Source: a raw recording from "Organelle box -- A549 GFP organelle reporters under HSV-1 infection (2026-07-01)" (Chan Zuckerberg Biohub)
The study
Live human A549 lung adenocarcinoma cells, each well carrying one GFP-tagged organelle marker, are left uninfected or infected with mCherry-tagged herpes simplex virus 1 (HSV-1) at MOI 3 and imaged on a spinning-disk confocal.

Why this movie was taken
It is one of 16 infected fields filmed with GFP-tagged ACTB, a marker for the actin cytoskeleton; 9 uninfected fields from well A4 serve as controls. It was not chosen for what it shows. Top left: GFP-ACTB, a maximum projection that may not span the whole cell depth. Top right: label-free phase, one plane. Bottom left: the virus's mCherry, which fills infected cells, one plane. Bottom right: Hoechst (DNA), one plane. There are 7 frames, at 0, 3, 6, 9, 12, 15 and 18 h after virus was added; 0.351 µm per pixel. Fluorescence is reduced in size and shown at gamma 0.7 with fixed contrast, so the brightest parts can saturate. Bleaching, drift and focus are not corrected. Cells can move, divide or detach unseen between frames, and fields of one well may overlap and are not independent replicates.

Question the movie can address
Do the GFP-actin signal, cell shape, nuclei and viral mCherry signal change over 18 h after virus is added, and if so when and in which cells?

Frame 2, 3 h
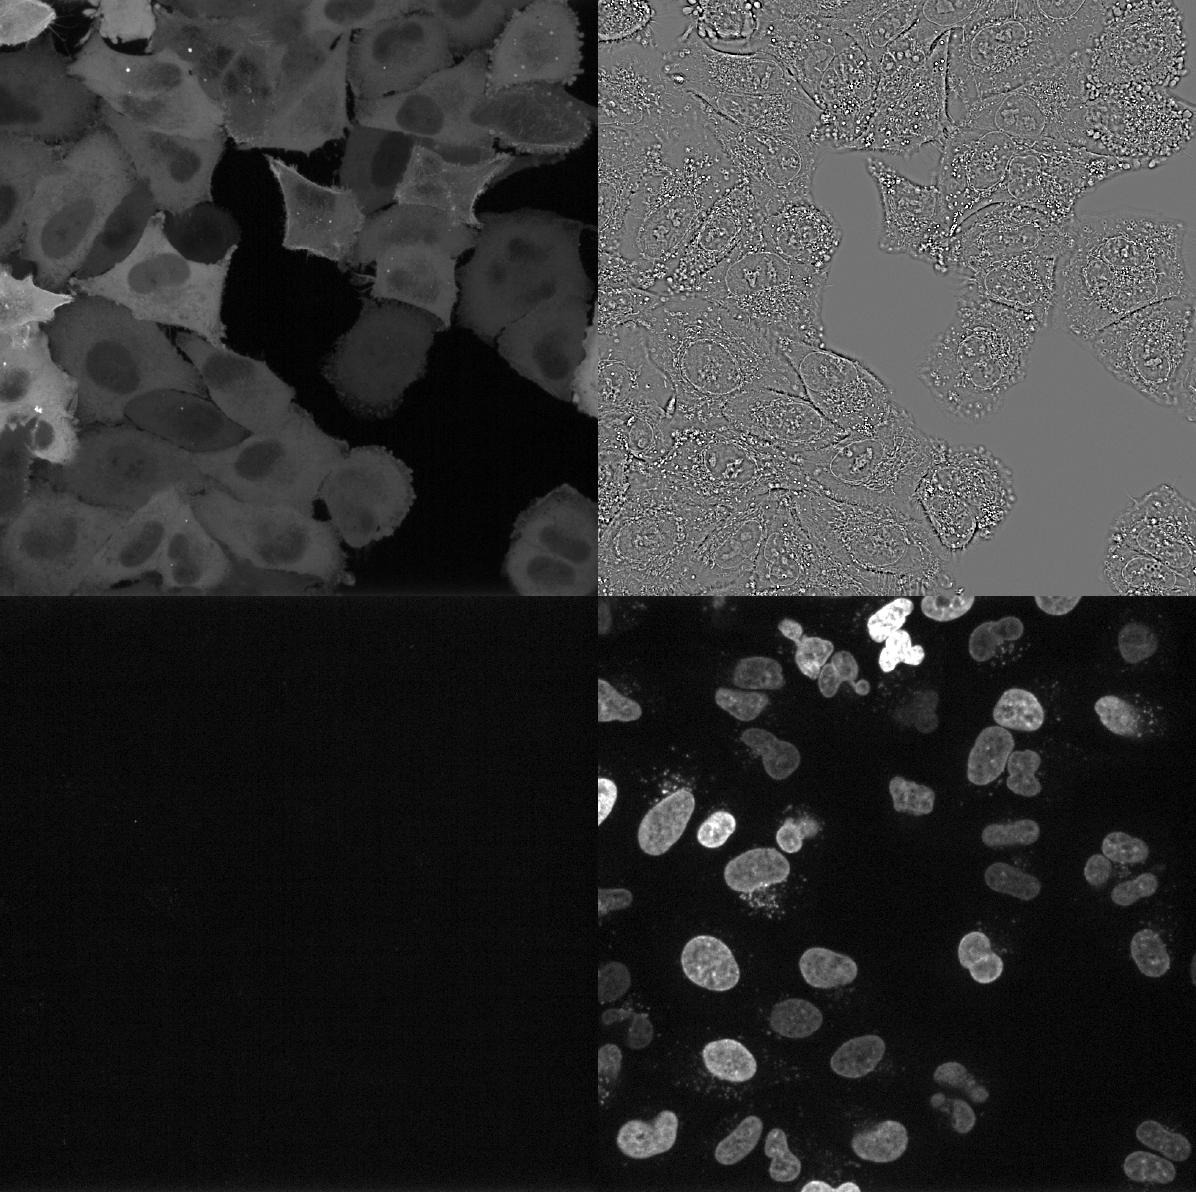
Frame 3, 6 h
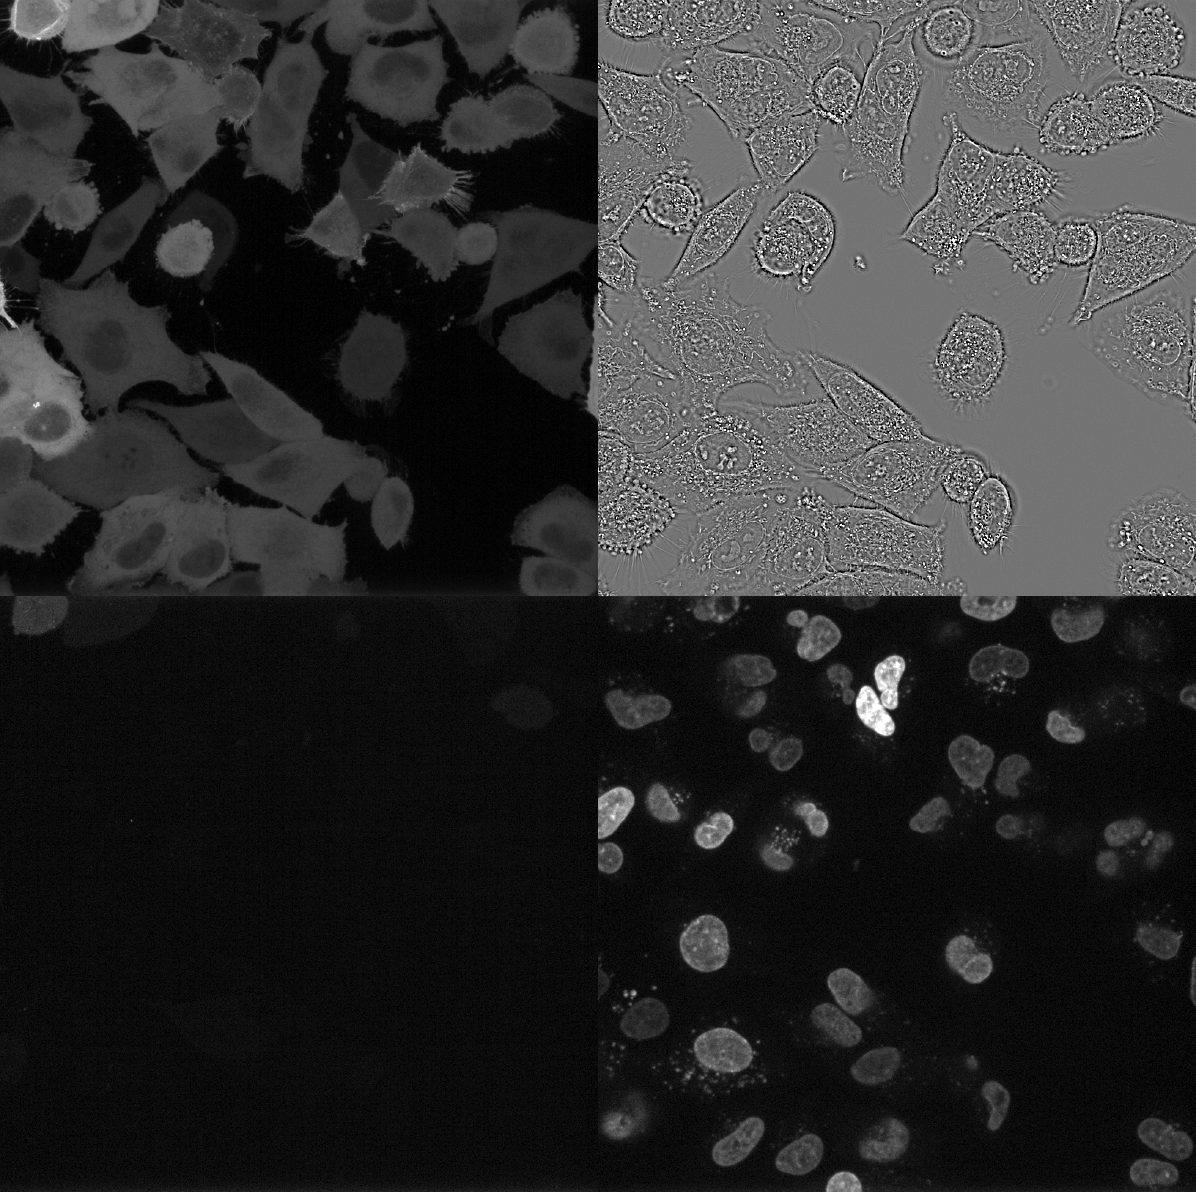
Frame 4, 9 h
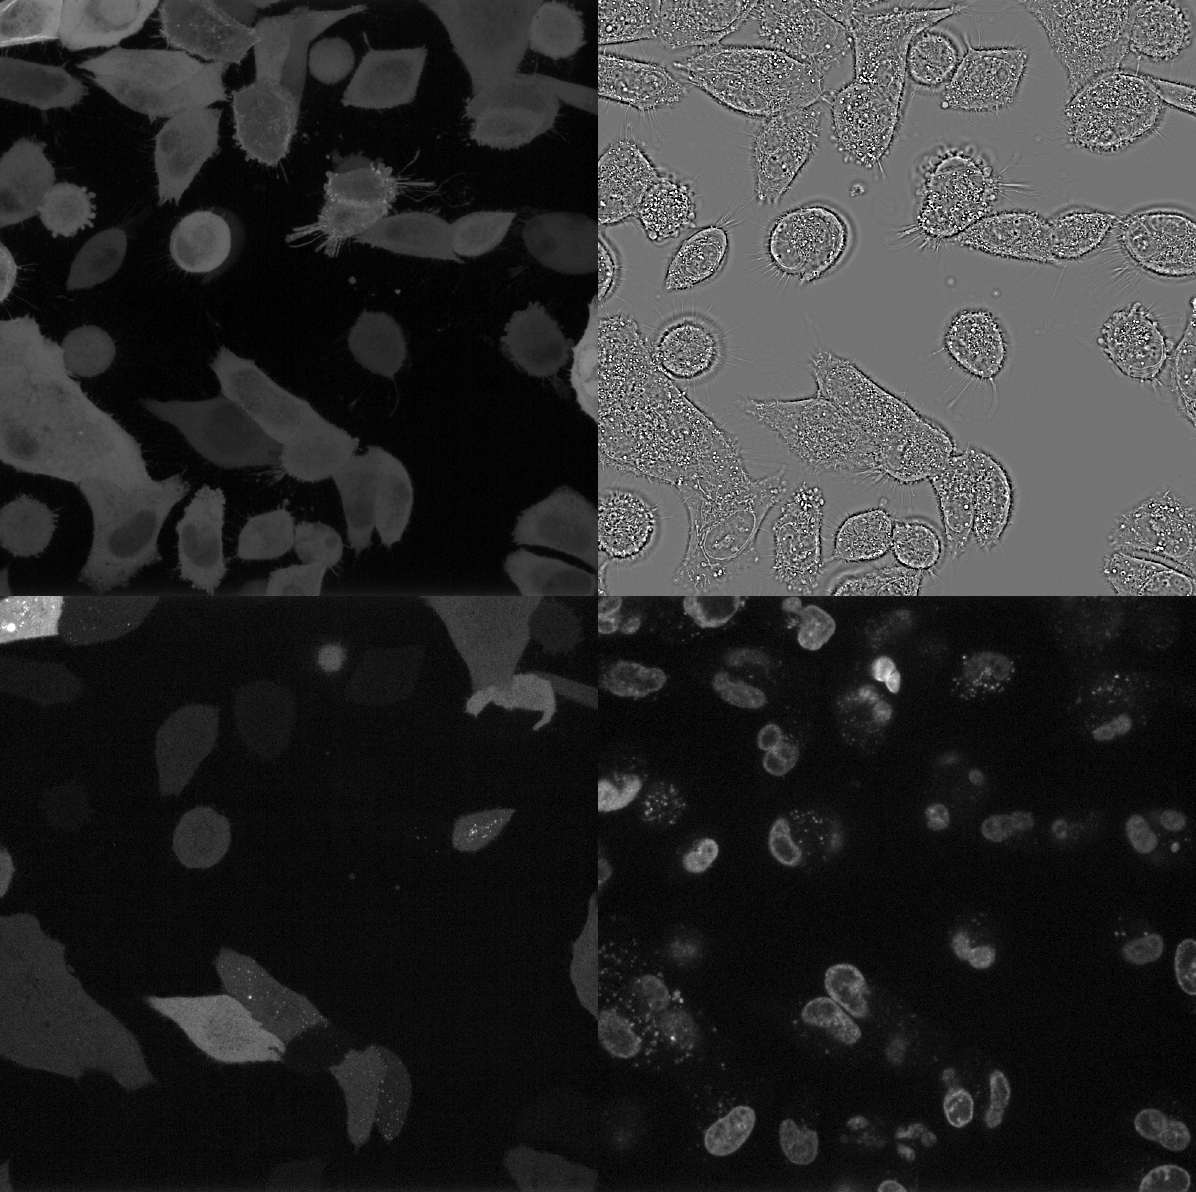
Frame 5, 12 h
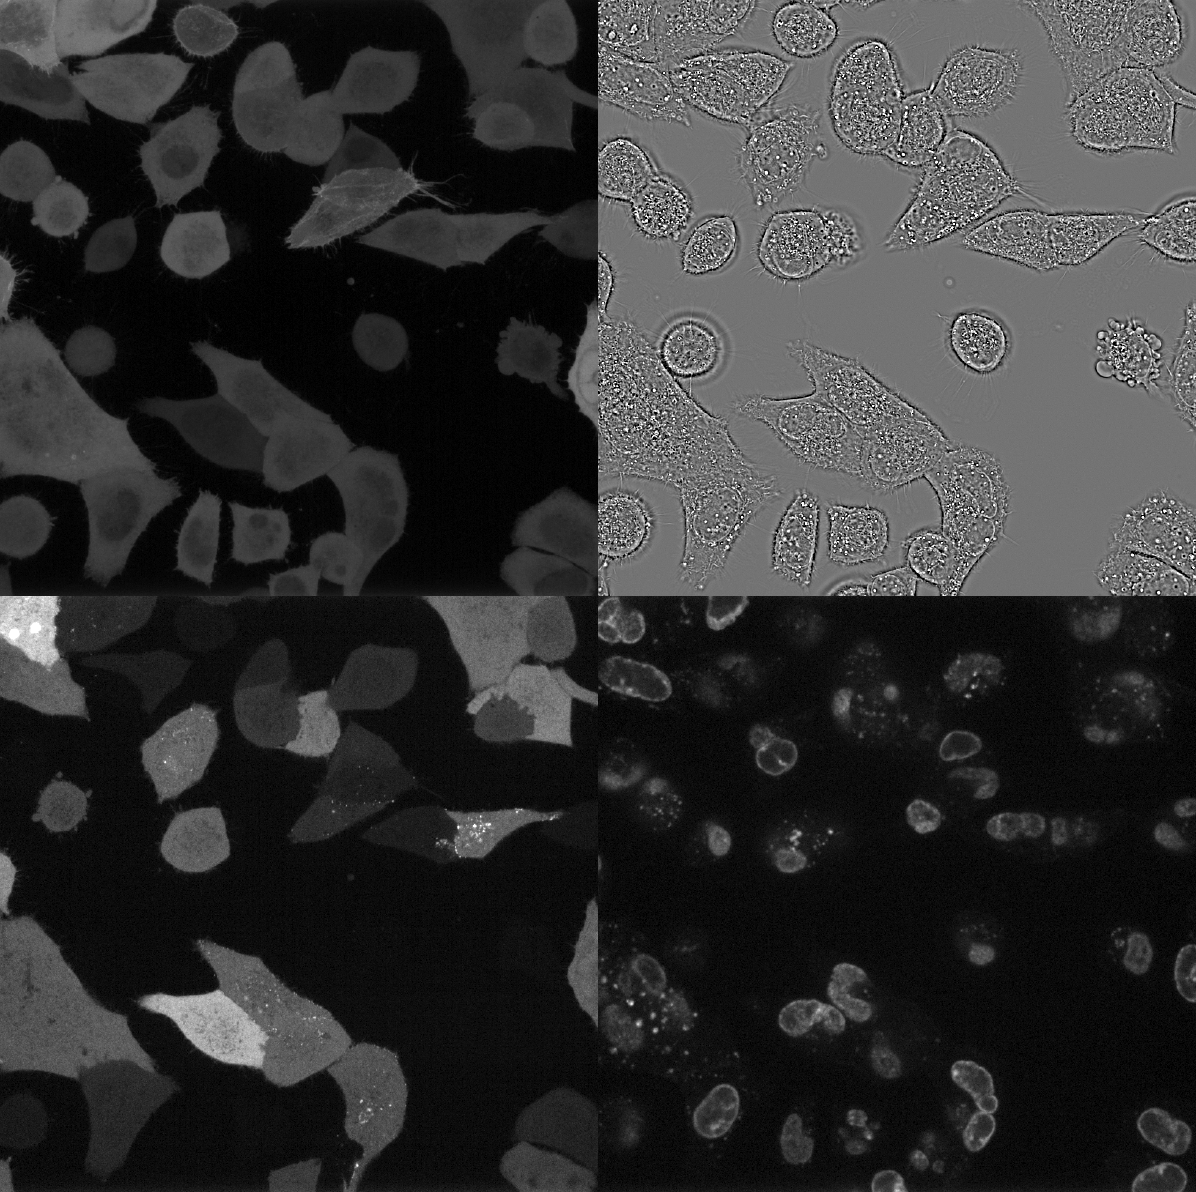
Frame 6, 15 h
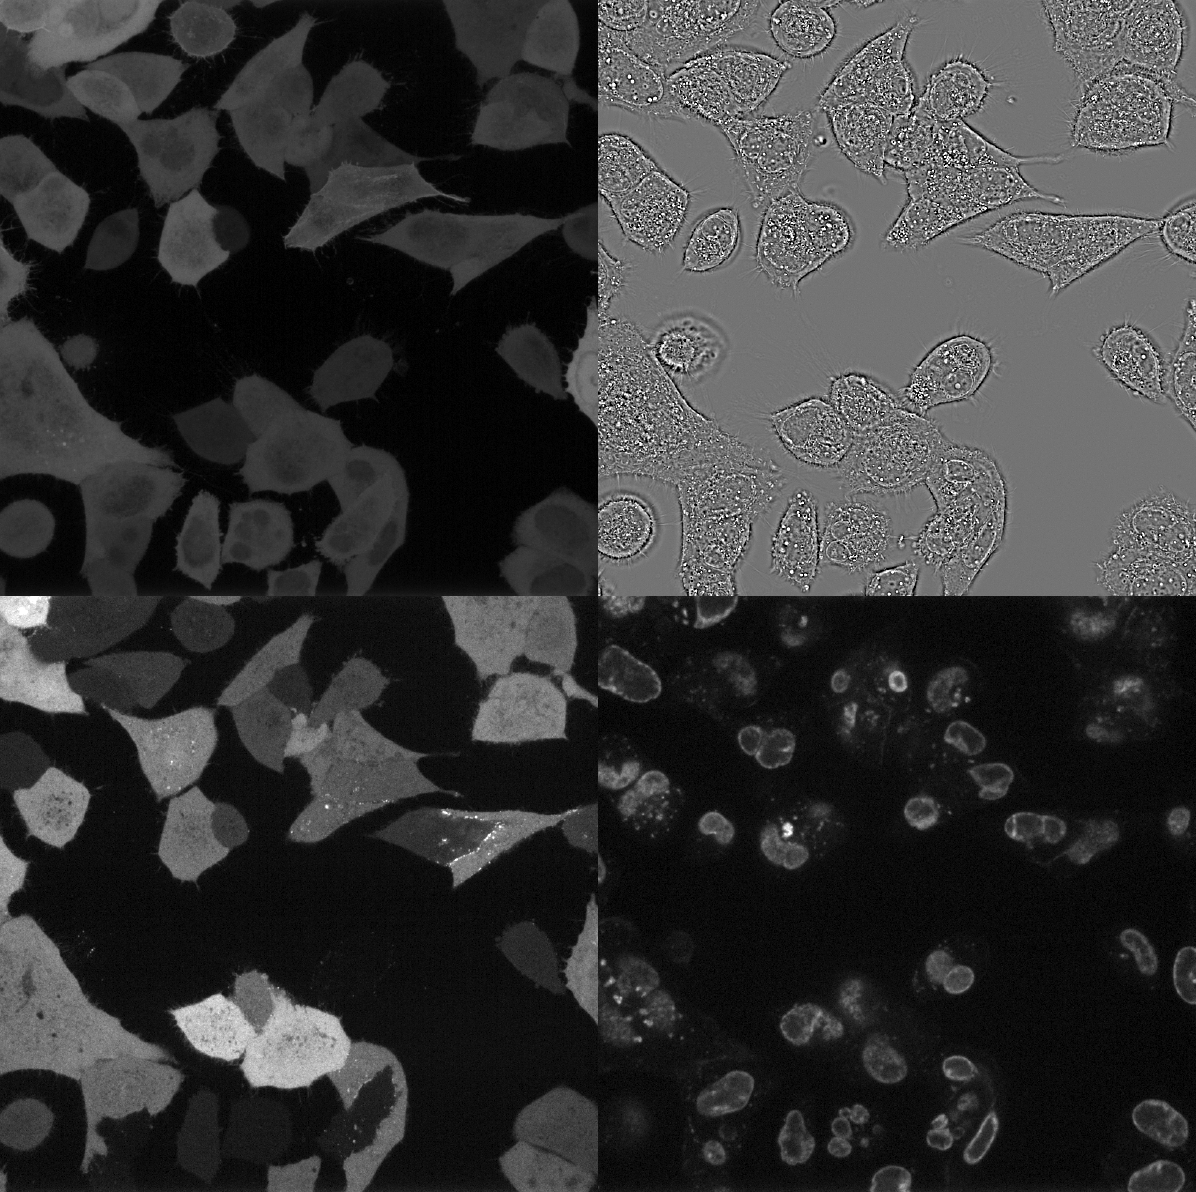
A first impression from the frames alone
Contraction comes before viral expression and partly reverses as expression rises; spread cells tend to express first and rounded cells later. Seen: the sheet contracts at 3-6 h, when almost no cell has detectable mCherry. At 9 h much of the mCherry signal is in cells that stayed broad, while many compact cells are dim or dark. From 12 to 18 h several compact cells flatten again as their mCherry rises. Known: HSV-1 cytopathic effect is usually described as progressive rounding, and US3 and other viral proteins remodel actin. Inference: there may be two phases, an early contraction caused by entry, inoculum or a paracrine stress signal, then a viral gene product that relaxes the cortex or restores adhesion. Alternatively, rounding may delay expression, or contraction may be a transient stress that wears off by itself. Exceptions exist: one partly rounded cell was already faintly positive at 6 h, and a compact central cell was moderately positive at 9 h. Single-plane mCherry may also under-report tall cells. Contraction appeared in the infected well but not the control well, so a handling difference remains possible.

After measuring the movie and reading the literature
Cells shrink before viral glow, then barely recover
In herpes-infected lung cells the sheet shrank and broke up before the virus's red reporter became visible in most cells, and some cells later flattened again slightly, but being spread out did not mark the cells that turned red first.

The cause of the contraction cannot be tested here: there is no mock or inactivated inoculum, no immediate-early reporter, and one infected and one control well. Of the reader's three claims, one holds, one is small, and one fails.

The early contraction holds. In 4 of 4 infected fields the share covered by cells fell from 0.69-0.81 at 3 h to 0.40-0.53 at 9 h; in 0 of 2 control fields did it fall. A threshold scaled to each frame's brightness agrees, and phase shows the rounding directly in the main movie. At 6 h, with the loss well under way, 2 of 40 cleanly outlined cells were clearly red; at 18 h 43 of 48 were. "Before viral expression" is still too strong. The record does not give the reporter's promoter, and immediate-early products would be unseen. My one attempt to show advanced infection in dim contracted cells, by ring-like chromatin, came out negative.

The reversal is real in tracked cells but small. They were 17% larger at 15 h than at 9 h (n=28), yet not at 18 h. Field coverage regains about 8-16% of the loss. Its link to expression is suggestive only. From 9 to 12 h, 26 of 32 red cells grew while 9 of 12 dim cells shrank, but the difference weakens with the dim cut-off (p=0.001, 0.081, 0.213) and is absent from 12 to 15 h. Growth does not scale with the mCherry rise, and cells switching on grow no more than those already on. No relaxing viral product need be assumed.

The claim that spread cells express first fails. At 9 h area and mCherry are unrelated (r=0.01, n=67), including in the main movie (-0.04); my first outlines had given a weak lean (r=0.21, p=0.14). Area at 6 h predicts nothing (n=21), a small test. Late in the movie, larger cells are brighter (r=0.47 at 18 h), which may be what the reader sensed, but it is not onset. Single-plane mCherry could affect any of these relations.

Rounding is classical HSV-1 cytopathic effect, and actin changes around a late mCherry reporter are published. Contraction then re-spreading is established for vaccinia. Nine literature searches did not turn it up for HSV-1, a limited look. What remains new is a weak, transient re-flattening in HSV-1-infected A549 cells, in fields of one well.

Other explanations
1. Inoculum, medium or handling difference between wells B4 and A4 (about 15%). For: one well each, no documented mock inoculum, contraction before mCherry. Against: it begins between 3 and 6 h rather than at once, persists, and 43 of 48 cells turn positive. Not excluded.
2. Paracrine or shared stress signal from a few early cells (about 10%). For: the sheet contracts while 2 of 40 cells are red. Against: at MOI 3 most cells should receive virus directly (Poisson expectation). Not excluded.
3. Rounding delays expression, or spread cells express first (about 5%). Against: r=0.01 at 9 h, n=67. The 6 h prediction test has only n=21, so a moderate effect stays possible.
4. Re-spreading is clock-time recovery, independent of infection. For: no graded relation to mCherry, no extra growth at onset, no dim/positive difference at 12-15 h. Against: dim cells tended to shrink while positive ones grew at 9-12 h, sensitive to cut-off.
5. Projection, display or excerpting. The GFP maximum projection may miss thin lamellae, but rounding is plain in phase and survives a brightness-scaled threshold, so it could not have produced the contraction. It could have produced part of the few-percent rebound. Single-plane mCherry can misreport tall or thin cells and could hide or create area-mCherry relations. Three-hour sampling cannot order shape change and reporter more finely than 3 h.
6. Tracking selection: overlap and shape filters drop moving, merged and detached cells.

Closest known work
Nearest: PMC7948757 (passages opened), dual-reporter HSV-1 timestamping. Same: stress-fibre changes begin during stage 2 and rounding in stage 3, around the appearance of late gC-mCherry. Differs: rounding continues to the end; no re-spreading in the passages read.
Nearest for the two-phase form: PMC5425256 (opened), vaccinia contraction, maximal about 3 h 40 min, then re-spreading with loss of F11. Different virus, faster.
PMC6249643 (opened): vaccinia shrink and recovery cycles; HSV-1 in HeLa, no contract-and-recover account in passages read.
PMC10374626 (opened): HSV-1 in HeLa and A549; cell size showed no correlation with HSV-1 gene expression. Fixed cells.
PMC5671993 (opened): HSV-1 onset varies by over 3 h between cells.
PMC10317221 (opened): rounding as classical HSV-1 CPE, absent in a VP22 mutant.
PMC13431605 (abstract only): US3 drives F-actin remodelling.
PMC6570482: opened, no passage matched.
Left as new: a weak, transient re-flattening after HSV-1 contraction in live A549 cells, possibly tied to reporter-positive cells.

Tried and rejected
Area at 6 h as predictor of 9 h mCherry: none (rho 0.09, n=21). Circularity v mCherry: none. Growth v size of mCherry rise, overall and in small cells: none. Growth boost at onset: none. Nuclear ring index to show advanced infection in dim contracted cells: separated bright cells only. Dim v positive growth at 12-15 h: none. Phase-based coverage: unreliable, halo and filled holes. First outlines used mCherry edges, so I repeated the tests with GFP-only outlines; the 9 h lean in the main movie disappeared and the re-spreading link became cut-off dependent. Other nominal results from many tests, not relied on: mCherry at 6 h v growth 6>9 h rho 0.54, p=0.012; growth v mCherry rise 15>18 h rho 0.48, p=0.005; growth v starting mCherry 15>18 h rho -0.39, p=0.025; stratified area-mCherry at 15 h r=0.40, p=0.01 with first outlines but 0.18, p=0.20 with GFP-only. All p values are exploratory and uncorrected.

